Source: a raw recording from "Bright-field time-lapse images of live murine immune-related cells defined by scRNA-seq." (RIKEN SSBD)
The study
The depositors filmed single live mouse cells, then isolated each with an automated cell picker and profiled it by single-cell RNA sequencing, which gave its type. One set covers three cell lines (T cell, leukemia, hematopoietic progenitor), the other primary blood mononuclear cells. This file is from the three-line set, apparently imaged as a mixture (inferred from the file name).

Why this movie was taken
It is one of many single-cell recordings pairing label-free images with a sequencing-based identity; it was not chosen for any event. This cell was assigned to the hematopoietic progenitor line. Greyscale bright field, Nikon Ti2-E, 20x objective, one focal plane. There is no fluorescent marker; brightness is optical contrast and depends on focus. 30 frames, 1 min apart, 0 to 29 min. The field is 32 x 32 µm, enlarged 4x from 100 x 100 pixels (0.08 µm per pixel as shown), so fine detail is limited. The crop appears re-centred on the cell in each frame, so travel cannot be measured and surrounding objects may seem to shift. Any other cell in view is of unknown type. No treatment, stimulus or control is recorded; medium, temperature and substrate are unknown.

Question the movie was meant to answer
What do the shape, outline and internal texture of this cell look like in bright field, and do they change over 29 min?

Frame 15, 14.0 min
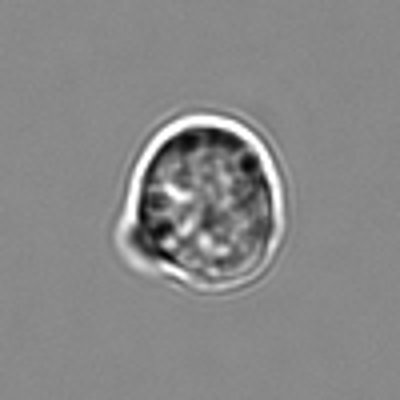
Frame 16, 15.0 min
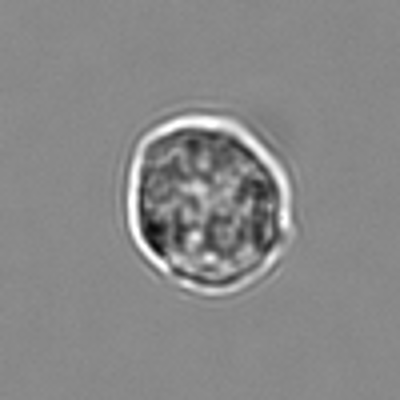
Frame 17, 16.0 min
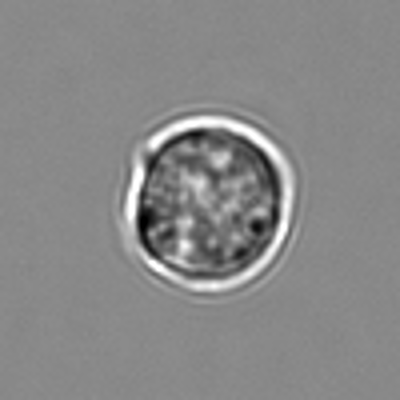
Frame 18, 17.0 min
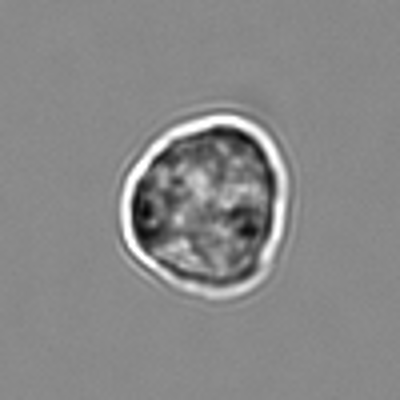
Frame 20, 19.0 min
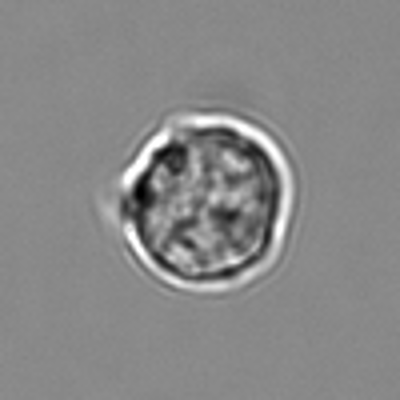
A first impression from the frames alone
The yielding site and the dark patch beneath it travel together along the cortex. Seen: the left-side protrusions are not fixed at one angle. Judged by eye from the cell centre, the yielding site lies about 30-35 degrees below the left pole at 14 min, near the pole at 19 min, 25-30 degrees above it at 24 min, and somewhat lower again at 26-29 min. Dark cytoplasm sits under the site for most of this time, and dark bodies lie at the lower-left cortex at 13 min, before the clear 14 min bleb. Inference: this may be one persistent, internally marked patch that rotates with the cell or migrates along it, with organelle-rich cytoplasm marking where the cortex will yield. The notes treat the 14, 16 and 19-29 min events as recurrence on a flank and do not connect them as one drifting site. Caveats: the dark patch may partly be bleb-base optics, and 15-18 min is hard to track.

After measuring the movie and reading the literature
Dark patch drifts with bulging site, then separates
In one mouse blood-progenitor cell, a dark patch under the surface slid about 90 degrees around the edge in 11 minutes and all five clear blurred lobes seen in that time came out within about 12 degrees of it, but in the last five minutes larger lobes stayed on the left where the patch could no longer be followed.

Rounded blood-forming cells often push out small lobes. Do the lobes in this one cell come from a single moving region marked by dark cytoplasm, or do they merely recur on one flank?

First, what failed. In the last five minutes (25-29 min) the largest lobes stay at 162 to 177 degrees while the patch beneath fades or breaks up: 0 of 5 of those lobe frames can be tied to a followed patch, and darkness there, before or during the lobe, is not above chance as a group. Within the earlier window, lobe and patch share a trend but no minute-by-minute coupling (detrended r -0.39, n=5). A dark patch at the upper left in the first six minutes carried no lobe, and darkness was not raised before the 14-min lobe. Small outline bulges also occur off the patch at 15, 17 and 21 min.

What holds is narrower. From 13 to 24 min darkness just beneath the edge travels from lower left (231 degrees) over the left pole to upper left (about 140), some 6 degrees per minute. None of 2000 time-shuffled stacks was as coherent, and the drift persists when every lobe frame is removed (p 0.001), so it is not just the optics of a bleb base. All five clear blurred lobes in that window, at 216, 186, 174, 168 and 156 degrees, lie within 12 degrees of it. In 4 of 5 the place was already dark one minute earlier (p 0.025 against rotated angles). The window was chosen after viewing.

A strong competitor is a direction fixed in the image. Protrusion vectors lean left in 6 of 6 movies, two of them weakly, and a leukemia cell holds a left lobe throughout. Flow, tilt, a gradient or optics could do this. It fits the late locking, not the early drift. Concave outline as the cue is disfavoured: the sites were convex beforehand. Whether the whole cell rolls is undecided. Joint travel was shown in 0 of 5 other movies; plate6_90 has a weaker drift of the same sign.

The best reading is a polar region that drifts and then settles, at about 45 percent. Its identity, content and any effect on the cortex are untested. Cropping and enlargement do not rotate the image, so they should not create the drift. The record is silent and no source paper was found. The nearest paper opened shows pre-assembled flotillin poles in unstimulated progenitors, found at the uropod after stimulation (PMC2794375). What remains is a patch and a lobe site seen drifting together in one unlabelled cell: a small observation, not a mechanism.

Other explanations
Rival 1, about 25-30%: a direction fixed in the image sets the lobe site, perhaps with the patch passing by chance. For: mean protrusion vectors in 6 of 6 movies point left of vertical (173, 188, 169, 231, 203, 185 deg); R 0.94, and p 0.003 for the 5 others alone; the leukemia cell keeps a lobe near 180 deg throughout; late lobes lock at 162-177 deg. Against: two of the vectors are weak (resultants 0.20, 0.12), the test was chosen after looking, and lobes moved from 216 to 156 deg at 14-24 min. Flow, tilt, stage motion, gradient or optical asymmetry cannot be separated.
Rival 2, about 5-10% as sole cause: bleb-base optics. For: lobes are blurred, plate6_90 shows dark under lobes. Against: drift persists without lobe frames, p 0.001-0.01.
Rival 3, a sub-case of the best explanation: passive roll of a cell with a marked patch. Undecided.
Rival 4, about 15%: independent lobes on one flank, the shared trend being chance. For: n=5, detrended r -0.39. Against: monotonic lobe angles, one-minute-ahead darkness.
Rival 5, under 5%: lobes form at concave outline. Against: the outline at the lobe angle one minute earlier was convex (curvature z +1.0 for 14-24 min, +1.2 for all 10), though an earlier lobe at the site may contribute.

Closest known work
Nearest: PMC2794375 (opened in passages). Flotillin platforms are pre-assembled and polarised in unstimulated hematopoietic cells including progenitors and are found at the uropod after chemokine; whether the platform gives rise to the uropod is left open there. Same: a pre-existing marked pole in rounded hematopoietic cells. Differs: fluorescent raft marker, chemokine; no joint angular drift in the passages read. Left as new: an unlabelled patch and lobe site seen drifting together for 11 min in one progenitor.
PMC2808253 (opened in passages): MTOC and microtubules lie in the T-cell uropod; nocodazole destabilises it, with blebbing and frequent turning. Differs: drug-treated migrating human T-cell line.
PMC10778383 (opened in passages): in HT1080 cells polarised blebs form on the vimentin-poor side. Same: internal asymmetry marks the bleb side. Differs: depletion, and no drift.
PMC5532237 (opened in passages): concave outline predicts bleb sites in Dictyostelium. Differs: here the sites were convex beforehand.
PMC9337749 (opened, keyword passages only): review of bleb positioning; one general passage returned.
PMC4328143 (not opened; abstract): contractility fluctuations trigger stable-bleb polarity in zebrafish progenitors.
Circus movements (blebs travelling round a cell) are recalled from older embryology; searches 20 and 29 found no open paper, so this is an untested lead that could make the drift less new.

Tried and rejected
Could processing have produced it? There is no projection or averaging. Each frame is a re-centred crop enlarged 4x; re-centring removes translation but does not rotate the image, and centres were refitted per frame, so an 85-90 deg angular drift is not made by it. Defocus and single-plane optics could darken lobe bases; removing lobe frames leaves the drift. Movement out of the focal plane could hide the patch after 25 min. One-minute sampling can miss lobes.
Rejected or negative: full-circle darkness maxima jump after 25 min; whole-movie dark-to-edge correlation peaks at lag 0 (0.17), with no lead; rigid rotation suggested by annulus correlation (-8 to -10 deg/min) has intervals including zero off the patch; outline concavity.
Control drifts that exceed shuffles: plate6_90 (-13, p 0.03 at 0-8; -5, p<0.005 at 8-25; -6.5, p 0.03 at 12-25 min) and plate15_43 (-17.5, p<0.005 at 17-30 min), coherence 0.16-0.42 overall; plate12_28 is borderline (-6, p 0.05 at 0-8 min). So drifting texture alone is not unique to this cell.
A debris shadow shifts about 5 um left relative to the cell over 17-29 min, which would put the lobe at the rear if the debris is fixed; unproven, not used.

